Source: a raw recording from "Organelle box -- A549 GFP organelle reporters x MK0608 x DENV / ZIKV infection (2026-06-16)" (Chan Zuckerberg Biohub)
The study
Live A549 human lung adenocarcinoma cells carrying one GFP organelle marker and one mCherry virus reporter are imaged with or without dengue or Zika virus, in DMSO (vehicle) or MK-0608, an inhibitor of viral genome replication.

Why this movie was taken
It is one of nine fields of well A3, the uninfected DMSO control for this marker; companion movies show uninfected cells with 30 µM MK-0608 and dengue-infected cells with DMSO or MK-0608. Top left: GFP-G3BP1 (stress-granule marker). Top right: label-free phase, one plane. Bottom left: mCherry pAL40, a dengue infection sensor; from general knowledge, not the record, such sensors are anchored in the endoplasmic reticulum and move to the nucleus when cut by viral protease. Bottom right: merge, GFP green, mCherry magenta. Spinning-disk confocal, 0.353 µm per pixel before any resizing for viewing. Four frames, at 0, 6, 12 and 18 h after the first; cells can move, divide or detach unseen between them. GFP is a maximum projection that may not span the whole cell depth. Fluorescence is reduced in size, with gamma 0.7 and fixed contrast; the brightest parts can saturate. No bleaching, drift or focus correction. Fields of one well may overlap and are not independent replicates.

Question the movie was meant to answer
Without virus or drug, how are G3BP1 and the sensor distributed in the cells, and does either distribution, or the cell layer, change over 18 h?

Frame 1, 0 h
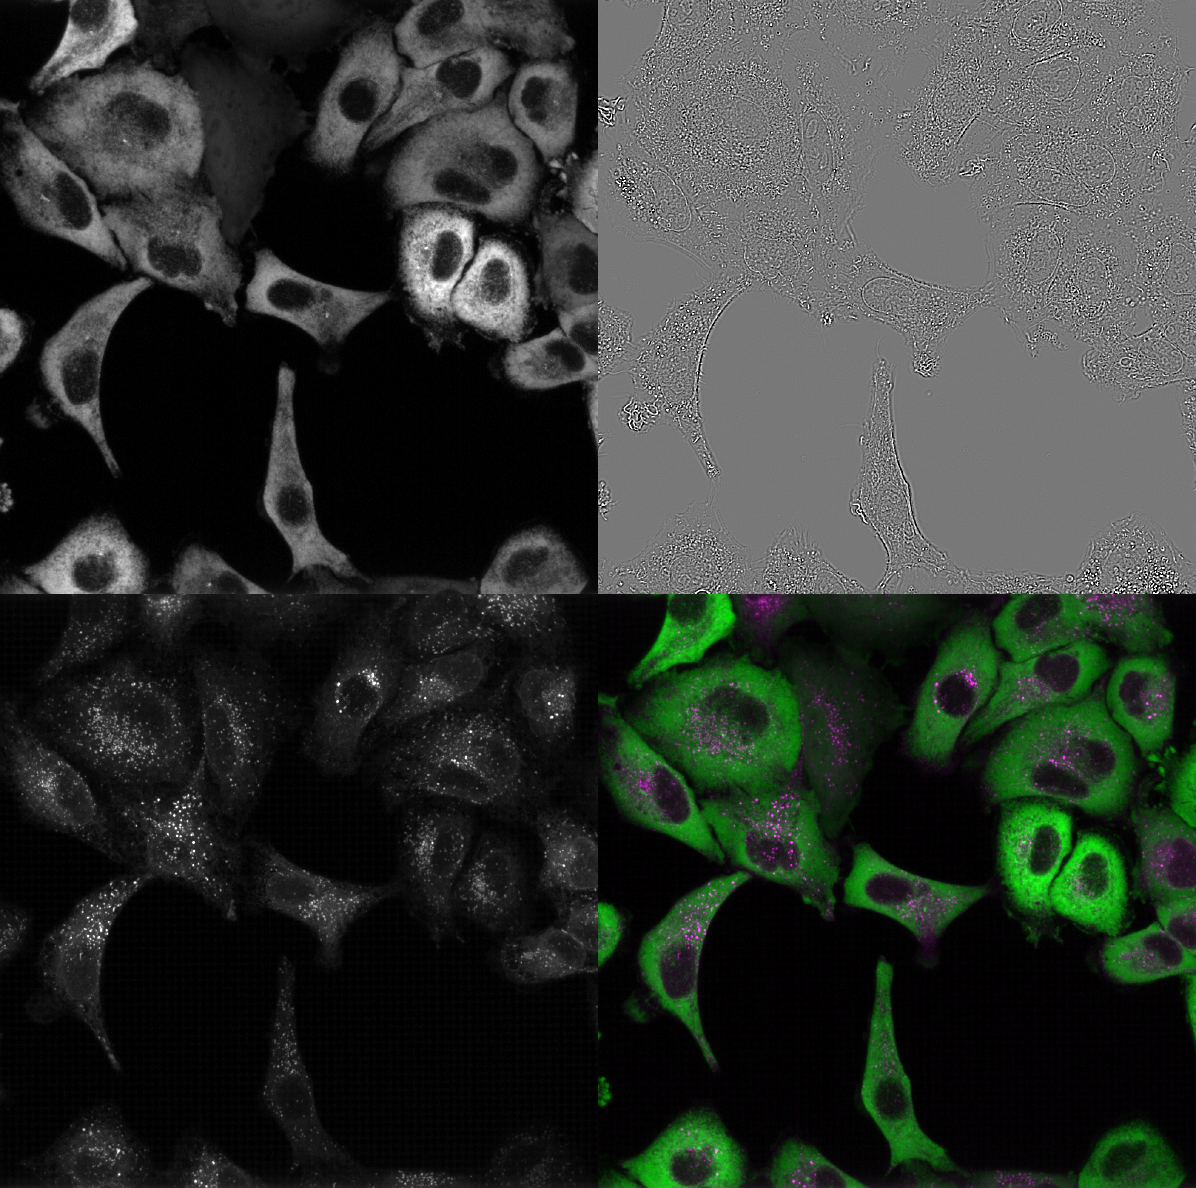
These A549 lung carcinoma cells are in a resting, unstressed state. G3BP1 is an RNA-binding protein that normally stays dispersed in the cytosol. When translation initiation stalls, it binds the mRNA released from ribosomes and condenses with it into stress granules. Here GFP-G3BP1 fills the cytoplasm smoothly and is largely excluded from nuclei; the rare small specks, at most one or two in some cells, fall well short of a granule response. Its level varies between cells, up to a bright adjoining pair, possibly sisters, which probably reflects uneven reporter expression. One very dim flat cell differs in kind: its nucleus is brighter than its cytoplasm, so its signal is probably autofluorescence or free GFP rather than intact G3BP1 fusion.

The dengue sensor should stay tethered to the ER until viral protease releases it to the nucleus. It forms a faint cytoplasmic haze and a thin rim around many nuclei, as expected for a protein in the ER and the nuclear envelope continuous with it, plus many bright puncta, often clustered beside the nucleus. Nuclei carry only faint signal. The puncta do not match a plain ER network; they may be lysosomes, where mCherry stays fluorescent (PMC3931630), or aggregates, but no marker here tells these apart. Most lack a matching G3BP1 focus, which argues against stress granules.

The layer is subconfluent, with about 28 cells covering half the field: cells spread in contact with neighbours, while spindle-shaped cells extend into open substrate. One large cell appears binucleate. With neither virus nor drug, the next 18 h test how stable both distributions are as cells move and grow.

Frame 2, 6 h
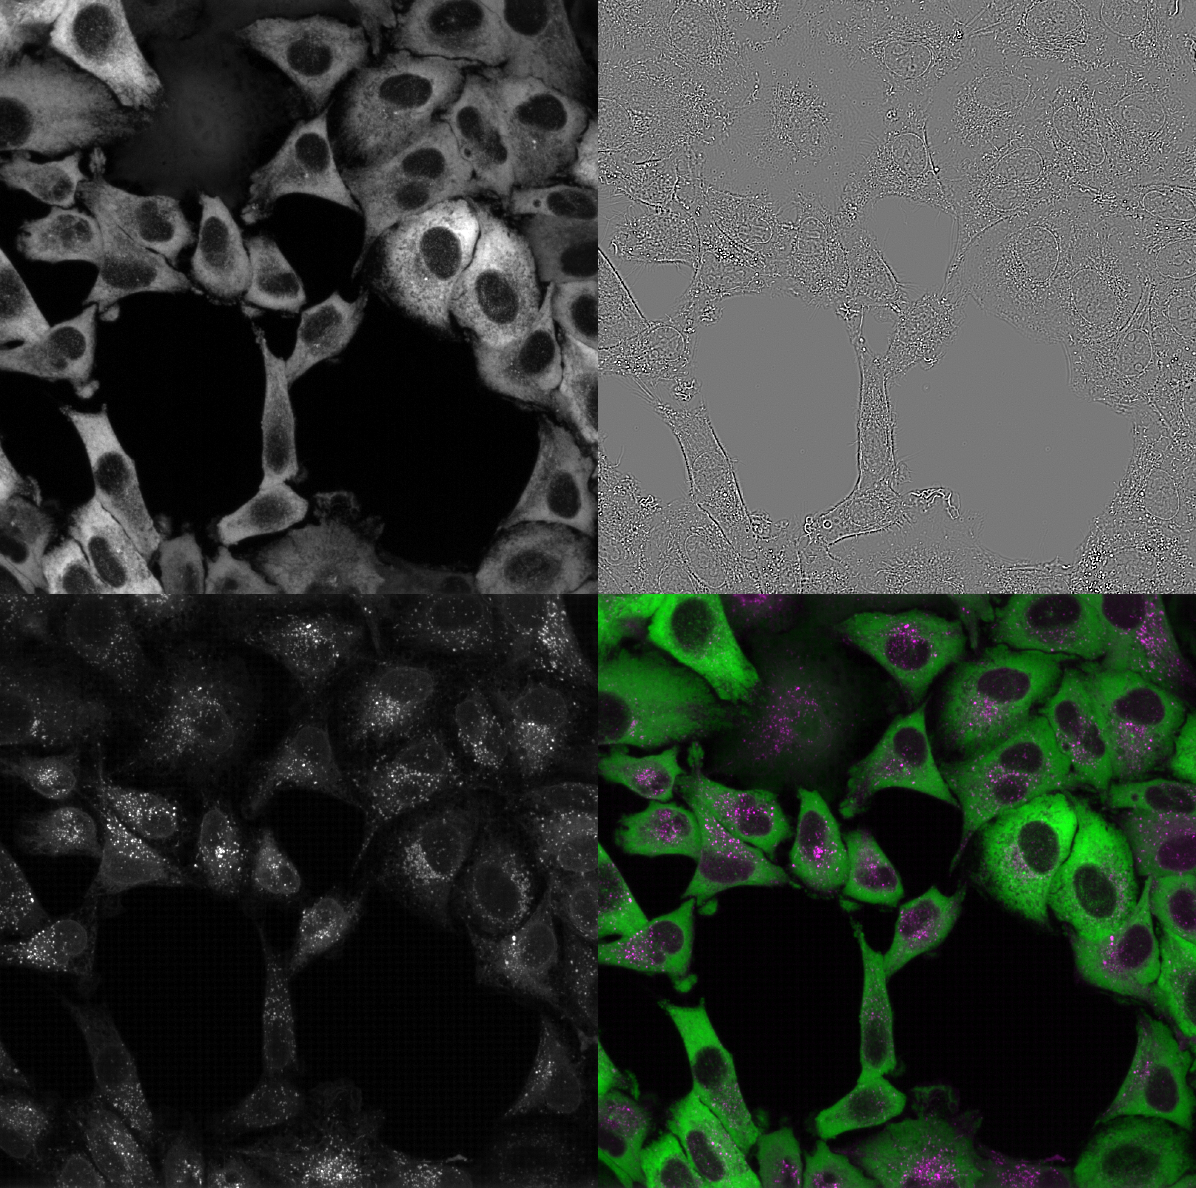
The layer is growing and rearranging without a stress response. The field now holds about 43 cells, up from 28, many of them small and adjoining, such as the chain that runs between the open areas. Divisions between frames probably contributed, but no mitosis is caught, and six hours is only about a quarter of an A549 population doubling (23.6 h in one study, PMC7781920), so cells migrating in likely account for part of the rise. The bright pair has spread and flattened, and its nuclei are about 1.6 times larger in projected area. This fits growth through the cell cycle, flattening as the cells spread, or both; it does not date their birth. Cells have also moved enough that most cannot be matched with confidence. Cover has risen from about half to two thirds of the field, though large stretches of substrate stay bare.

G3BP1 remains dispersed in the cytosol and low in nuclei, with no granule burst even as cells change shape, so translation is probably not broadly stalled. The sensor still forms perinuclear puncta. Several small, thick cells also show a weak diffuse signal over the nucleus inside its sensor-lined rim, perhaps ER lying above or below it or a little free sensor. No nucleus fills brightly, so there is no sign of protease-like release in these uninfected cells.

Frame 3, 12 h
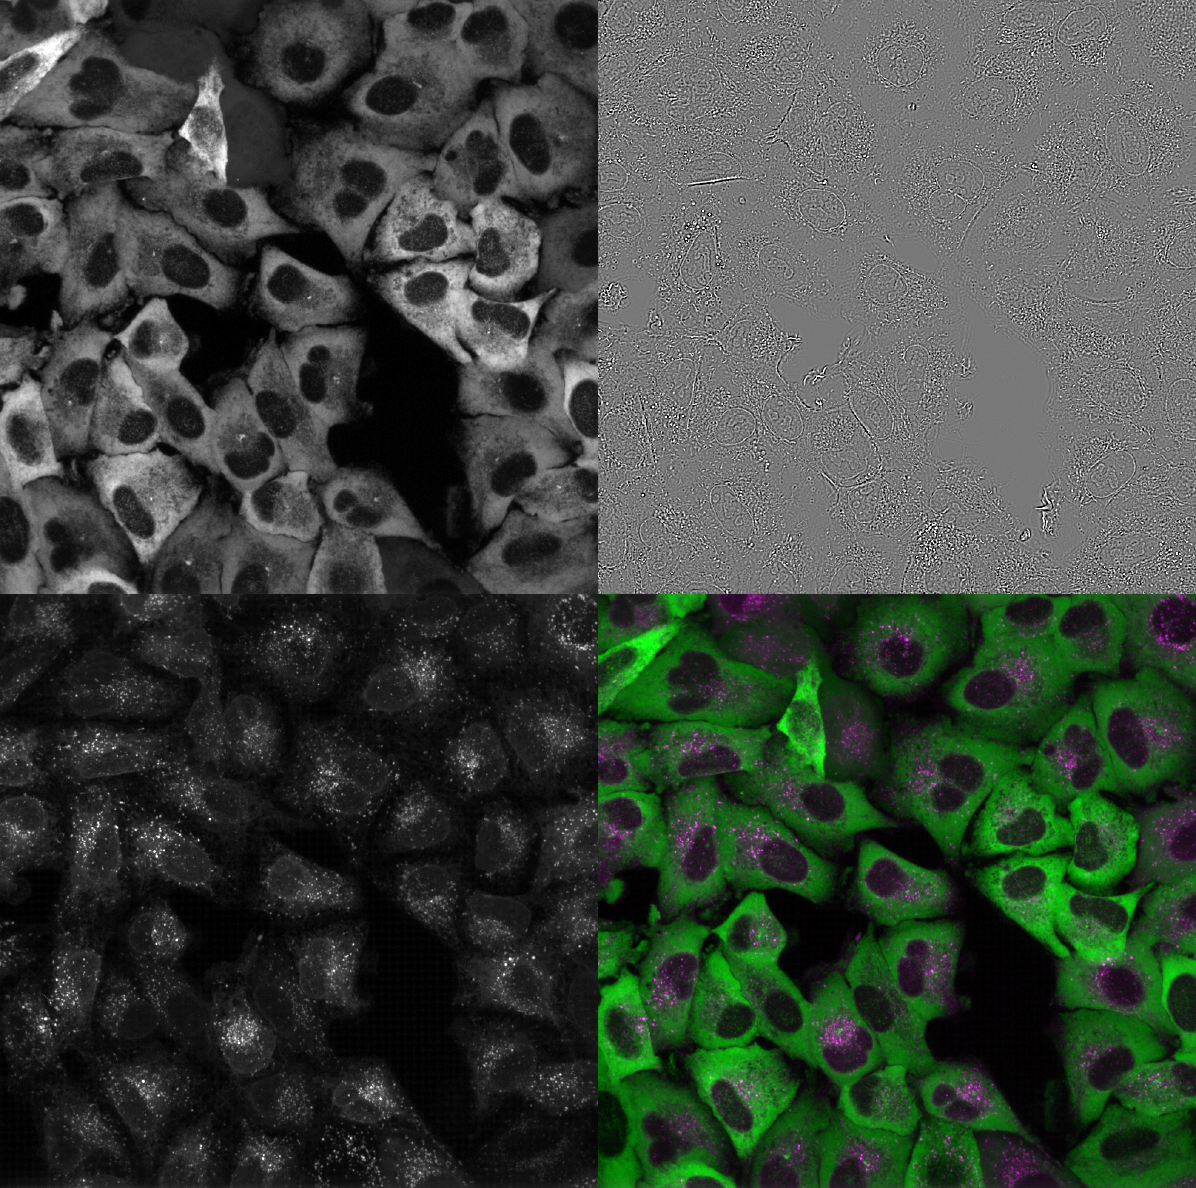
The cells are dividing and closing the layer. Where the bright pair lay at 6 h there are now four adjoining cells of similar high G3BP1 level, with smaller nuclei. The simplest reading is that both divided in between, although the mitoses were not caught; their large nuclei at 6 h then fit growth toward mitosis, and near-synchrony fits sisters. The very dim cell may have done the same: one broad dim cell with one nucleus has given way to two small dim cells, with a slender bright cell wedged between them, though a dim neighbour moving in is not excluded. Elsewhere, cells have spread and migrated over most of the bare substrate, leaving about an eighth of the field open, and broad polygonal cells replace the spindle-cell bridge.

G3BP1 stays cytosolic. As in the earlier frames, some cells carry one or a few small specks beside the nucleus. They sit on sensor puncta no more often than nearby cytoplasm does, so a shared juxtanuclear address is enough to explain their closeness. They could be aggregates or small condensates, and are too sparse for a stress-granule response. The sensor remains punctate and perinuclear. Many nuclei are faint ovals outlined by a thin rim, the nuclear-envelope share of the ER, but none fills brightly, so release is still not evident.

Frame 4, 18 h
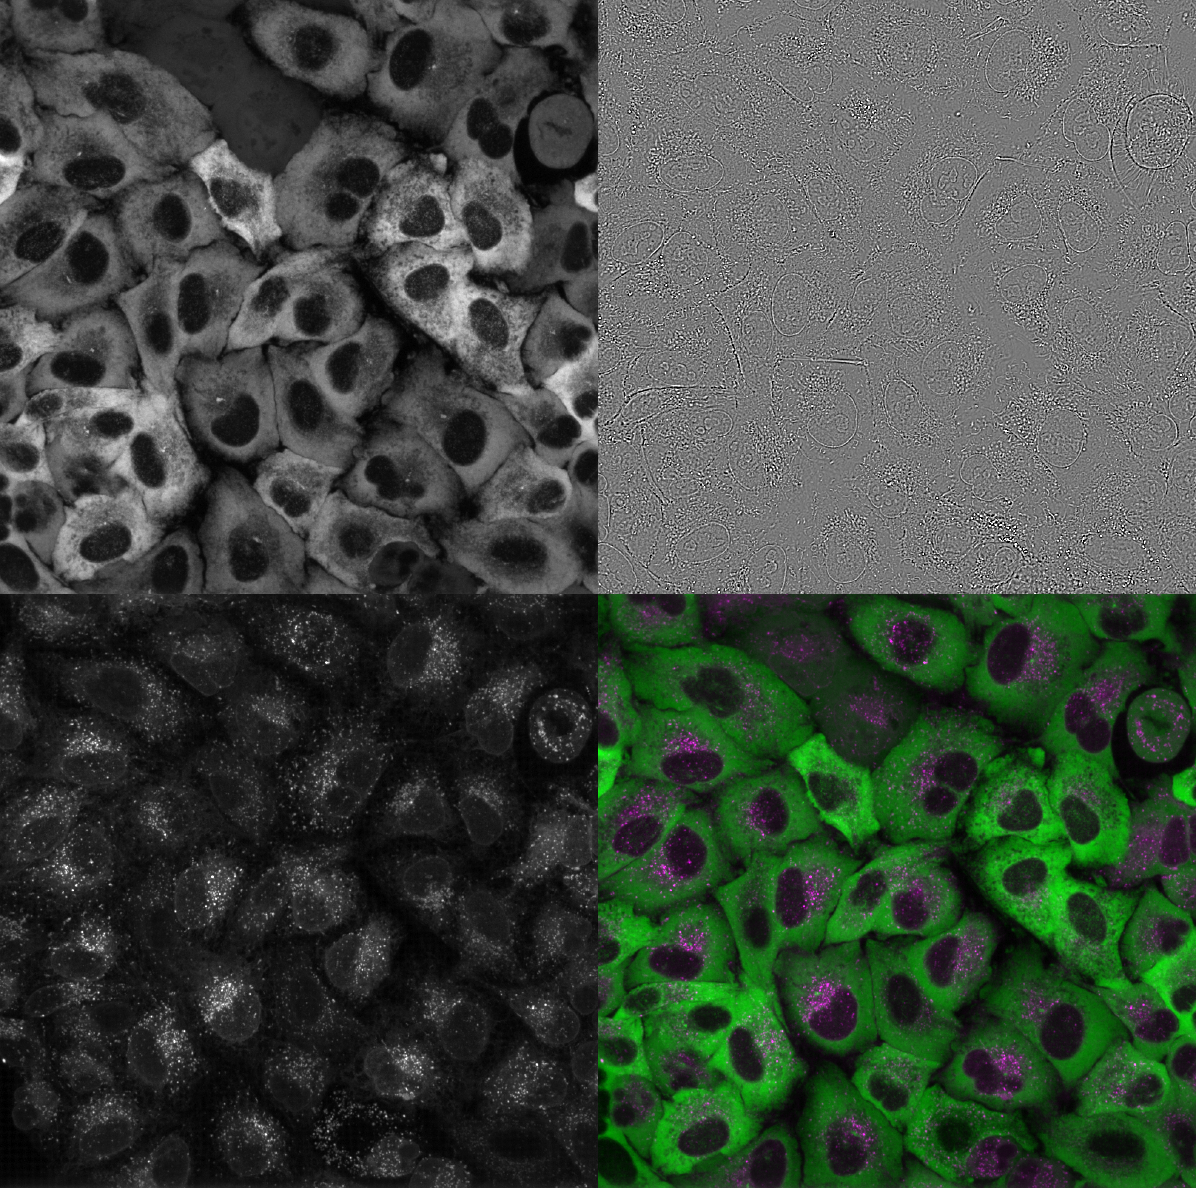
The cells have nearly closed the layer, which now covers about 95% of the field, spreading into most of the bare substrate and tightening into a mosaic with narrow gaps. Proliferation is now seen directly: one cell has rounded up, and G3BP1 fills it except for a central bar and a short separate strand. This is probably late prometaphase or metaphase: with the nuclear envelope gone, G3BP1 mixes throughout but is kept out of the packed chromosomes. Its sensor puncta form a ring around a wider clear zone that takes in the bar, as expected if the spindle keeps ER and other membrane organelles out. Its smooth, even body argues against a dying cell. The bright quartet remains four and has spread, as expected between divisions, and the two dim cells now lie side by side, as sisters could.

G3BP1 stays dispersed, so crowding and mitosis trigger no granule burst. A cell recognisable by its indented nucleus and dense sensor cluster keeps a G3BP1 speck in that indentation. A long-lived juxtanuclear aggregate or organelle-associated pool fits better than acute stress. The sensor remains punctate and perinuclear, with only faint, rimmed nuclear ovals. Over 18 h the layer changes while both distributions hold, giving a baseline for infected wells.

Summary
G3BP1 stays dispersed in the cytosol while translation runs and condenses with mRNA into stress granules when initiation stalls. The dengue sensor should remain on the ER unless viral protease frees it to the nucleus. At 0 h these A549 cells form a subconfluent layer, with smooth cytosolic G3BP1, low in nuclei, and mostly perinuclear sensor puncta over a faint ER-like haze and nuclear rims. By 6 h there are more cells in the field, and a bright pair has spread and its nuclei have enlarged. By 12 h four similarly bright neighbours occupy that place, so both cells probably divided unseen; one very dim cell has likewise become two. Others have spread over much of the bare substrate. By 18 h the layer is nearly closed. Cell number has doubled, from about 28 to 57, somewhat more than division alone should give in 18 h at a doubling time near 24 h (PMC7781920), and most of the excess comes by 6 h, so migration into the field probably contributed. One rounded cell with a central G3BP1-poor bar is probably in late prometaphase or metaphase. No granule burst or bright nuclear filling by the sensor appears in any of the four frames.

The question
The movie answers clearly for gross distribution at the sampled times, and partly for stability between them. All four frames show G3BP1 diffuse in the cytosol and low in interphase nuclei, with only sparse specks (roughly 10 to 15 clear ones per frame). The sensor stays punctate and mostly perinuclear, with nuclei no more than faintly visible, and its puncta per cell-covered area hardly change. The absences mean something: in a dengue-infected companion field the same sensor fills most nuclei by 12 to 18 h, and a few cells carry many bright G3BP1 granules. Two kinds of cell depart from the pattern: the rounded cell at 18 h, where G3BP1 fills the body around the probable chromosomes, and the very dim cells, whose weak signal is not excluded from nuclei and may not be intact fusion protein. The layer does change: cell cover rises from about 52 to 66, 88 and 95% of the field. Two other fields of the well also fill in, though fields may overlap. Stress granules can form and dissolve within hours, so brief episodes could be missed. One field on a compressed display cannot exclude small shifts or represent the well.

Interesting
1. A G3BP1 speck sits in the nuclear indentation of one recognisable cell at 12 and 18 h, near its sensor cluster. Across the field, specks coincide with sensor puncta no more than their surroundings do, so closeness alone does not make it lysosomal. It could be an aggregate or a small persistent condensate beside the centrosome. I am fairly sure of the speck, but not of its nature or continuity. Minute-scale imaging, photobleaching recovery, and poly(A) RNA, LAMP1 and centrosome staining would separate these.

2. The sensor's puncta do not look like a plain ER network, while its haze and nuclear rims do. Lysosomal turnover of the sensor is my leading guess for the puncta, with moderate confidence, since mCherry stays fluorescent in lysosomes (PMC3931630); aggregation remains possible. LysoTracker and an ER marker would locate the puncta, and blocking lysosomal degradation should change them if the guess is right. This matters because puncta and ER over the nucleus could hide a weak nuclear signal.

3. A binucleate cell appears beside the bright lineage in every frame, probably the same cell, while those neighbours divide. It may come from failed cytokinesis, but 18 h is shorter than one population doubling, so not dividing here is no evidence of arrest, and other cells also have lobed or paired nuclei. Confidence in its identity is moderate. Imaging every 10 minutes with DNA and cell-cycle reporters over two or more cycles would test whether it has stopped cycling.

